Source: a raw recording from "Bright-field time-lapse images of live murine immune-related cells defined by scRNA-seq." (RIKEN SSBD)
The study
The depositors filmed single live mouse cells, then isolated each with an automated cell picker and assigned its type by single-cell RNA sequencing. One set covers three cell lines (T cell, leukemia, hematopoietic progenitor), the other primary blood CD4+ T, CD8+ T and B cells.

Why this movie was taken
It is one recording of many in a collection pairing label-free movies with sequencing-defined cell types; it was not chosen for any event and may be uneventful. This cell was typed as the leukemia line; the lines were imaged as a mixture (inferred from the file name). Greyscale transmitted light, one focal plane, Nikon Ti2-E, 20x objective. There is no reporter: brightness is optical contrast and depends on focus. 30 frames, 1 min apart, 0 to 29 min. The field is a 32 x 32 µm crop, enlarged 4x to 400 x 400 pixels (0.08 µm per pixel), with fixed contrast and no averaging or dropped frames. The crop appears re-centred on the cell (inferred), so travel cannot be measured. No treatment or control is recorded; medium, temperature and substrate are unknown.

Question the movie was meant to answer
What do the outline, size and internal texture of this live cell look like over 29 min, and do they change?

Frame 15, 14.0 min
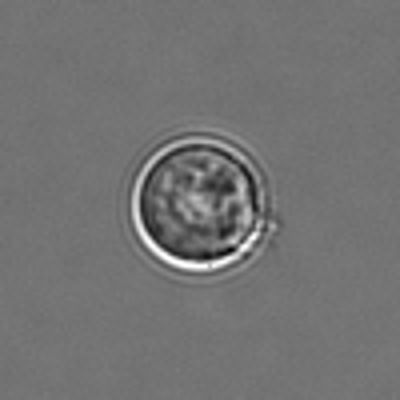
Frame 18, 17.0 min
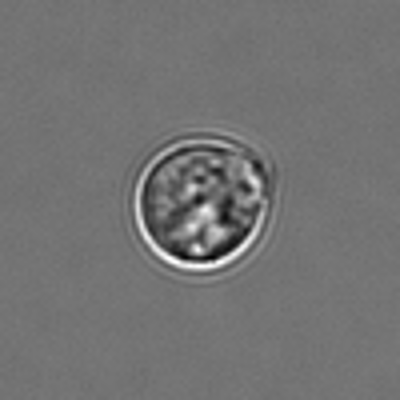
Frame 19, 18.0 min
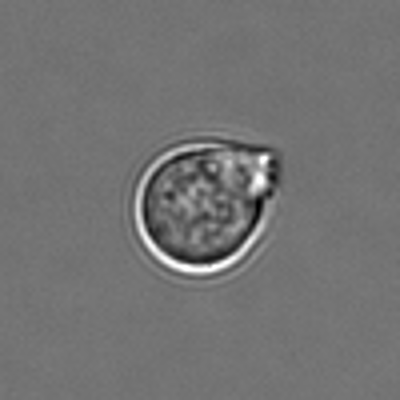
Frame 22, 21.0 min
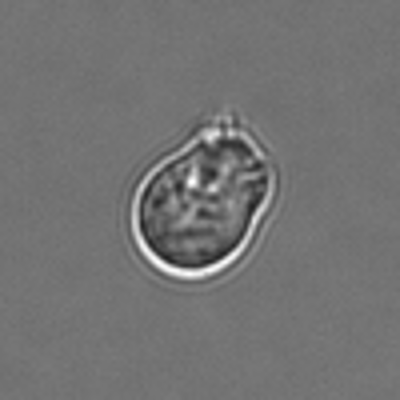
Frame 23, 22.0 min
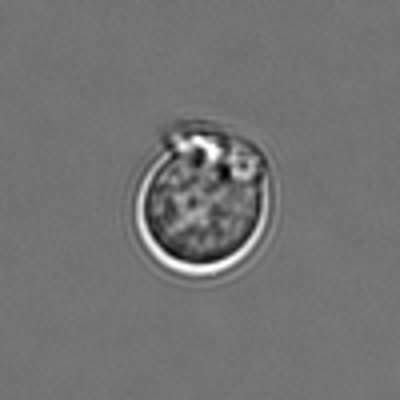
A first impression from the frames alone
The active cortical site appears to sweep one way around the cell before and during polarization. Seen in frames: the main protrusive site is at the lower right at 14 min, right at 15 to 16 min, upper right at 17 to 18 min, upper right to top at 19 to 21 min, and top at 22 to 23 min. The notes call this a right or upper bias, but the order looks like a gradual sweep through roughly a quarter turn or more, ending when activity returns to the right flank at 24 to 25 min. An earlier, less regular sequence from 6 to 10 min (top/upper right, right, lower right) runs the opposite way and is broken at 9 min. Established knowledge: blebs and actin waves can travel around the cortex in other cells. Inference: a wandering front, where each protrusion biases the next beside it, could explain both the persistence and the lack of a stable axis. A slow turn of the whole cell is the main alternative; the ring seen at 16, 18 and 19 min shifts much less than the active site, which weakly argues against it.

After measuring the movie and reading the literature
Protrusions shift along one side, no proven sweep
In one leukemia cell the busiest spot on the edge shifts by roughly 60 to 90 degrees over nine minutes, but in back-and-forth jumps that a one-way sweep, undirected wandering or a turning cell could all produce.

The tests a one-way sweep needs did not support it. Allowing for the window having been picked by eye, the ordering has p = 0.065 under shuffling and 0.14 when the cell's ordinary persistence is kept. A walk with the observed step sizes but random direction looks equally ordered one time in four. A sign-flip test finds no direction, but simulated sweeps show it could hardly have found one. Faster sampling, a cortex marker and a secure internal landmark do not exist here. There is one event in one cell.

What is seen: this rounded mouse leukemia cell, about 12 um wide, keeps throwing out small, short-lived protrusions, and at 18 to 23 min briefly becomes pear-shaped before rounding up. From 14 to 23 min the main site moves 56 to 89 degrees counter-clockwise depending on the definition, and its order correlates with time (0.77 to 0.85; in-window p 0.002 to 0.016 for ten definitions). It is not smooth. It jumps about 60 degrees at 16 min, when there is hardly any protrusion, drops back about 30, advances, and drops back at 23 min. At 19 min activity covers about 100 degrees of rim and at 24 min there are two sites.

Sites do stay close together in the second half of the movie (p 0.001 to 0.03 in seven of eight definitions). In the first half they do not, and over the whole movie the effect falls to p 0.018 to 0.10 once the constant outline is removed. The most economical reading is a broad active sector from about 14 min with a wandering maximum. Its cause is untested.

Turning of the whole cell remains open. Texture matching for 17 to 23 min sums to about 35 degrees, similar to the site's displacement, but with scores overlapping unrelated frames. The ring offered as a landmark cannot be followed securely. Crop jitter of about 0.1 um cannot make the protrusions, though one focal plane hides part of the surface.

No sweep repeats convincingly in five other movies, three of them measurable. Sites persist in one of those three, a leukemia cell with a fixed process; two leukemia movies are cropped across moving amoeboid cells.

The record reports nothing on this and no paper was found. The nearest opened paper, PMC2668753, shows that Dictyostelium pseudopods without cues usually split off 55 to 60 degrees from the last; travelling boundary waves are also known (PMC3305346; PMC3914813). What is left is a weak single example in another cell type.

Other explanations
1. True one-way travelling front, about 8 deg/min (roughly 0.8 um/min along a 6 um radius cortex): about 15%. For: in-window p 0.002 to 0.016. Against: scan-corrected p 0.065 to 0.14, backward jumps of about 28 and 22 deg, near-absent protrusion at 16 min, two sites at 24 min; 1 min sampling may alias faster waves.
2. Turning or rolling of the cell body carrying the active patch: about 22%, not excluded. Texture matching over 17 to 23 min gives turns in both directions (about +8, +4 to +10, +22, -12 to -16, -12, +18 to +20 deg), sum about +35 deg, similar to the +36 deg of the weighted site over the same frames. Match scores (0.26 to 0.47) overlap unrelated frame pairs (up to 0.40), so this neither shows nor refutes turning; in plate13_89 the method reads near-zero turn with scores up to 0.75. The bright rim crescent stays at 206 to 256 deg from 14 min, which may be optics or tilt. The first reader's ring is near the top at 16, 18 and 19 min; by 22 min a ring-like body sits upper right, identity uncertain, so the landmark argument against turning is not secure.
3. Optical, crop or measurement artefact for the ordering: about 8%. The fitted centre moves only 1.4 to 1.5 px, about 0.1 um, too little to create protrusions of up to 2.1 um, and there are no repeated frames. The constant outline does contribute to clustering, and a single focal plane hides protrusions above or below it. No averaging or dropped frames by the record; excerpting matters in that the ten-frame window was chosen by eye.

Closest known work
Nearest, PMC2668753 (opened, passages): Dictyostelium without cues; new pseudopods are not placed at random but usually split off about 55 to 60 deg from the previous one, mostly alternating right and left, interrupted by de novo ones. Same: local re-initiation and persistence with no external cue. Differs: amoeba, alternating rather than one-way, about 2000 pseudopods. Left as new: only that one rounded mouse leukemia cell shows a similar drift; no new mechanism.
PMC3305346 (opened, passages): non-adherent Dictyostelium show curvature waves travelling front to back at about 35 um/min. Same: activity moves along a free cell's boundary. Differs: about 40 times faster, sampled every 4 s; would be aliased here.
PMC3914813 (opened, passages): model of transient lamellipodia; notes protrusions travelling along the perimeter and cites lateral waves around spreading cells. Differs: adherent lamellipodia.
PMC5532237 (opened, passages): in Dictyostelium blebs favour concave membrane, including pseudopod flanks; a possible reason for neighbouring sites. PMC9337749 (keyword passages) and PMC7028084 (keyword passages): nothing on circling in the passages returned. PMC10553818, PMC7850500 and PMC5762918: abstracts only.

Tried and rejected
Whole-movie persistence as a robust finding: rejected after a check (absent at 0 to 13 min; p 0.018 to 0.10 after removing the constant outline). Rim-brightness change as the activity measure: dominated by the opposite side (221 and 238 deg at 19 and 21 min), so outline protrusion was used; that script failed before its plot because circle fits ran off the array in the badly cropped movies. Background fixed-pattern test for re-centring: correlations 0.08 to 0.17, uninformative. A small dark dot under the lower rim as a fixed mark: visible at nearly the same place in most frames, but the detector locked on other pixels; no claim rests on it. Clockwise run at 6 to 10 min: 5 points, p = 0.084. Sign-flip test of direction: underpowered.

